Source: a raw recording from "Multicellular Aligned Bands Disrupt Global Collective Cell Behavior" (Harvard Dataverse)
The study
The authors confine primary pig aortic valve interstitial cells to circular collagen islands printed on soft (~20 kPa) polyacrylamide gels and study their collective behaviour. The cell type is inferred from the paper; the files are unlabelled.

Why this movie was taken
It is one of a series of untreated islands imaged about daily; separate experiments used 50-frame time-lapses or calcium depletion with EDTA. Grey is 10x phase contrast, one panel; no fluorescence is shown. Standard medium (DMEM, 10% FBS). The island is nominally 400 µm across, about 1 µm per pixel (inferred). Four frames: culture day 1 (0.0 h, about 24 h after seeding), day 2 (27.5 h), day 3 (50.8 h) and day 4 (80.1 h). Per the paper, medium was changed every 48 h and a caspase dye (not shown) was added before imaging. Single cells cannot be followed between frames. The island was relocated and cropped each day, so focus, contrast and position vary; any black margin is outside the camera field. Each frame was divided by its smoothed background, then given one fixed contrast. Islands 1-1 and 1-2 come from one camera field, so they are not separate dishes. The record does not identify the stripes or debris in the background.

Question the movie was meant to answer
What do the cells on an untreated island look like on each of culture days 1 to 4, and what, if anything, differs between days?

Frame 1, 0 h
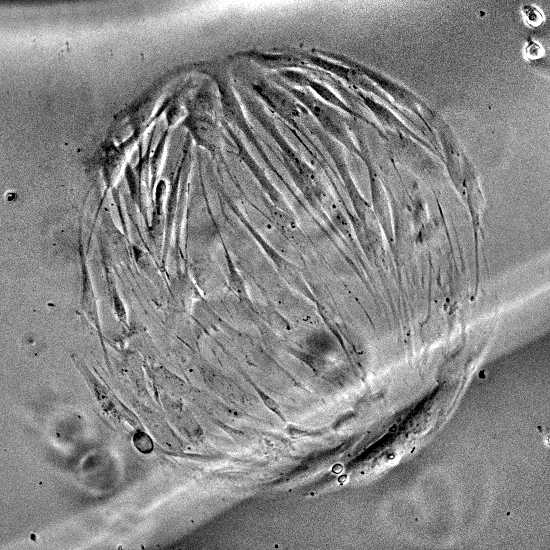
Aortic valve interstitial cells, the fibroblast-like cells that maintain the valve's matrix, are confined here to a collagen disc on a soft gel. They grip collagen through integrins and pull with actomyosin. In such cultures, cell-cell junctions, probably cadherin-based, can pass that pull between neighbours, so an island may act as one contractile sheet, with traction on the gel balancing tension between cells. The gel around the disc offers little adhesion, so the collagen edge sets the tissue boundary. Daily imaging asks whether an untreated island keeps its organization or changes over four days.

About a day after seeding, the cells have attached, spread and populated most of the disc. Most are long spindles with thin processes, in locally parallel groups: many fan from one sector of the rim across the interior, while others curve along the edge. This suggests that neighbours and the boundary guide alignment, though tension itself is not visible. The cells look thicker or more crowded near the fan's origin, and flatter, with faint borders, across much of the interior, where full confluence is hard to judge. Near the opposite rim a bright stripe hides cell detail, but the dark band there curves with the tissue edge rather than with the stripe, so it is probably a thick bundle of edge cells. Two rounded, refractile bodies lie off the collagen, and three rounded bodies, including a touching pair, sit at the rim; they may be unattached, dividing or dying cells.

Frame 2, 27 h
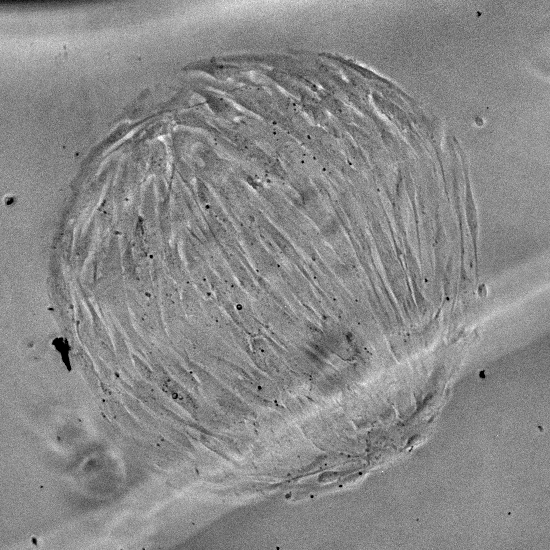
The valve cells have kept their sheet while rearranging within it. Long spindles still fan across the disc toward the opposite side, but the large, thick cells near the fan's origin have given way to finer, closely packed ones. Continued spreading could do this, possibly with division, though no mitosis is visible. Contrast roughly halved even in the cell-free background, so most of the apparent flattening may be optical.

The fan's convergence point has shifted about 15° around the rim and somewhat inward, beneath arcs of cells that follow the edge. On the flank beside it, the tissue border has advanced about 25-30 µm relative to fixed background marks, probably as cells filled bare collagen, while part of the far rim has drawn in by roughly 10 µm. Between the edge arcs the margin is slightly indented, perhaps where inward pull outweighs adhesion, but force is not measured.

The dark band near the far rim has faded more than the general loss of contrast would explain, so its bundle of edge cells has probably spread or thinned. Persistent alignment suggests neighbours and boundary still guide orientation.

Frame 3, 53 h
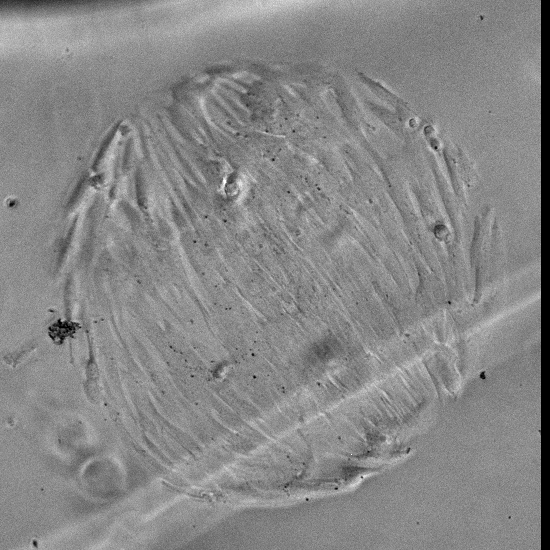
The valve cells have turned one fan into a broader, more nearly parallel array while remaining a sheet: across the disc, an alignment index rises from about 0.77 to 0.83, with the main direction nearly unchanged. The inner convergence point has dispersed, and spindles that fanned from it now end in several groups at or near that rim, where the long edge arc has broken up. A parallel array must meet the rim end-on at its two ends, but contraction may contribute: confined rat fibroblasts turn their edge cells radial between 24 and 48 h, which requires contractility and cell-cell adhesion (PMC8478414). Tension is not measured here.

The boundary is less uniform. On one flank, thin cells project about 15-25 µm past the former outline, while the rim where the arcs broke up has drawn in by about 10 µm. The opposite flank has mostly held. At the far rim the edge is uneven beside a pointed cell. Local shifts between adhesion and inward pull could do this, as could cells leaving the edge.

About six rounded bodies now sit on the sheet, including a touching pair at the rim. They could be cells rounding for division, dying or detaching, or loose cells resting on top. Death is plausible, since other printed valve-cell aggregates have stained for caspase (PMC10778193), but one phase image cannot separate these and no caspase signal is shown.

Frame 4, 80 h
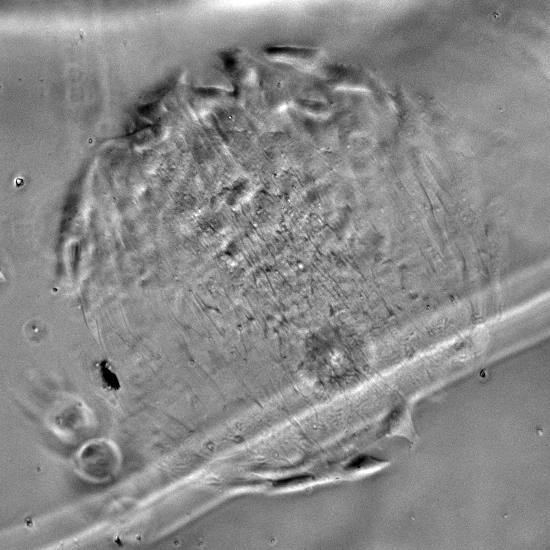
The valve cells still form one sheet on day 4, but it looks less even. Along the rim where the fan began, on one neighbouring flank and at the opposite rim, cells now form short, high-contrast ridges, suggesting that they have bunched up or overlapped. Actomyosin pull along the edge could gather them, or division could crowd them; neither is visible.

In the interior, distinct spindles have given way to a rough, granular layer crossed by fine lines that keep the earlier direction within about 10°, though less uniformly. These may be cell borders, stress fibres or deposited matrix. Broader ripples, not evident before, run roughly across them and could be folds in a contracting sheet. The focal plane clearly changed, since background objects look sharper or ringed, and it could exaggerate both; other islands imaged at the same visit also look granular.

At the far rim, a broad cell with pointed processes borders a concave edge, as if held at a few adhesions. Part of that rim now lies about 35 µm inside its day 1 position.

The rim's rounded bodies are no longer recognizable; they may have respread, detached or been washed away, or lie out of focus on the blurred side of the rim. Elsewhere the outline has broadly held, so the untreated island remodels without wholesale detachment.

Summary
Aortic valve interstitial cells grip a collagen disc, which limits where they can spread, and probably pull on it and on one another through actomyosin. The sheet should hold while adhesion and junctions balance that pull; force was not measured.

At 0 h (day 1), spindle-shaped cells fanned from one rim across most of the disc, with thick cells near the fan's origin, others curving along the edge and three rounded bodies at the rim. By 27 h they looked finer and more closely packed; one flank had advanced 25-30 µm, and the thick band at the far rim had faded, although contrast also halved in the cell-free background. By 51 h the fan had become a more parallel array, the edge arcs had broken up, and about six rounded bodies lay on the sheet. By 80 h short, high-contrast ridges lined parts of the rim, and the interior was granular but crossed by lines in the earlier direction.

The cells thus kept a shared orientation while remodelling their edge, and perhaps their thickness, without wholesale detachment.

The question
The movie answers partly. All four frames show an attached, aligned cell sheet with a roughly persistent outline. Day 1 has distinct spindles in a fan; day 2, finer, closely packed cells with one flank filled in; day 3, a more parallel array with a less regular rim and more rounded bodies; day 4, rim ridges and a granular interior. The changes in alignment and edge position are the firmest, from 0 to 51 h: a disc-wide alignment index rose from 0.71 to 0.77 to 0.83. Flattening by day 2 and the day 4 texture are less certain, because contrast and focus changed. In three other untreated islands the cells were poorly aligned on day 1, gained a shared direction by day 2 or 3 and looked granular on day 4, so this island was unusual mainly in aligning early. The movie cannot show which cells moved or divided, whether any died, or how tension changed.

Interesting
1. The day 4 ridges lie toward the two ends of the alignment axis and along one flank, while the other flank stays smooth. Cells may pull along their length and gather where the sheet is anchored. Confidence is low: rim contrast was similarly weighted on day 1, and focus may exaggerate height. Traction microscopy with confocal actin imaging, with and without blebbistatin, would test this.

2. Part of the far rim drew in beside a fixed background mark, by about 10 µm at 27 h and about 35 µm by 80 h, when a concave edge ended at a pointed cell. Few adhesions may carry concentrated tension there, an early site of detachment. The retreat is moderately certain, because the stripe crosses this edge; the mechanism is a guess. Paxillin imaging and laser cutting of that edge would test it.

3. Fine interior lines on day 4 follow the earlier cell direction, while broader ripples run across them. Aligned stress fibres or newly deposited matrix could preserve orientation as cells rearrange, and the ripples could be folds from contraction along the cells. Confidence is low: the lines may be cell borders and the ripples optical. Staining actin, fibronectin and junctions, then removing the cells to see whether the lines remain, would separate these.

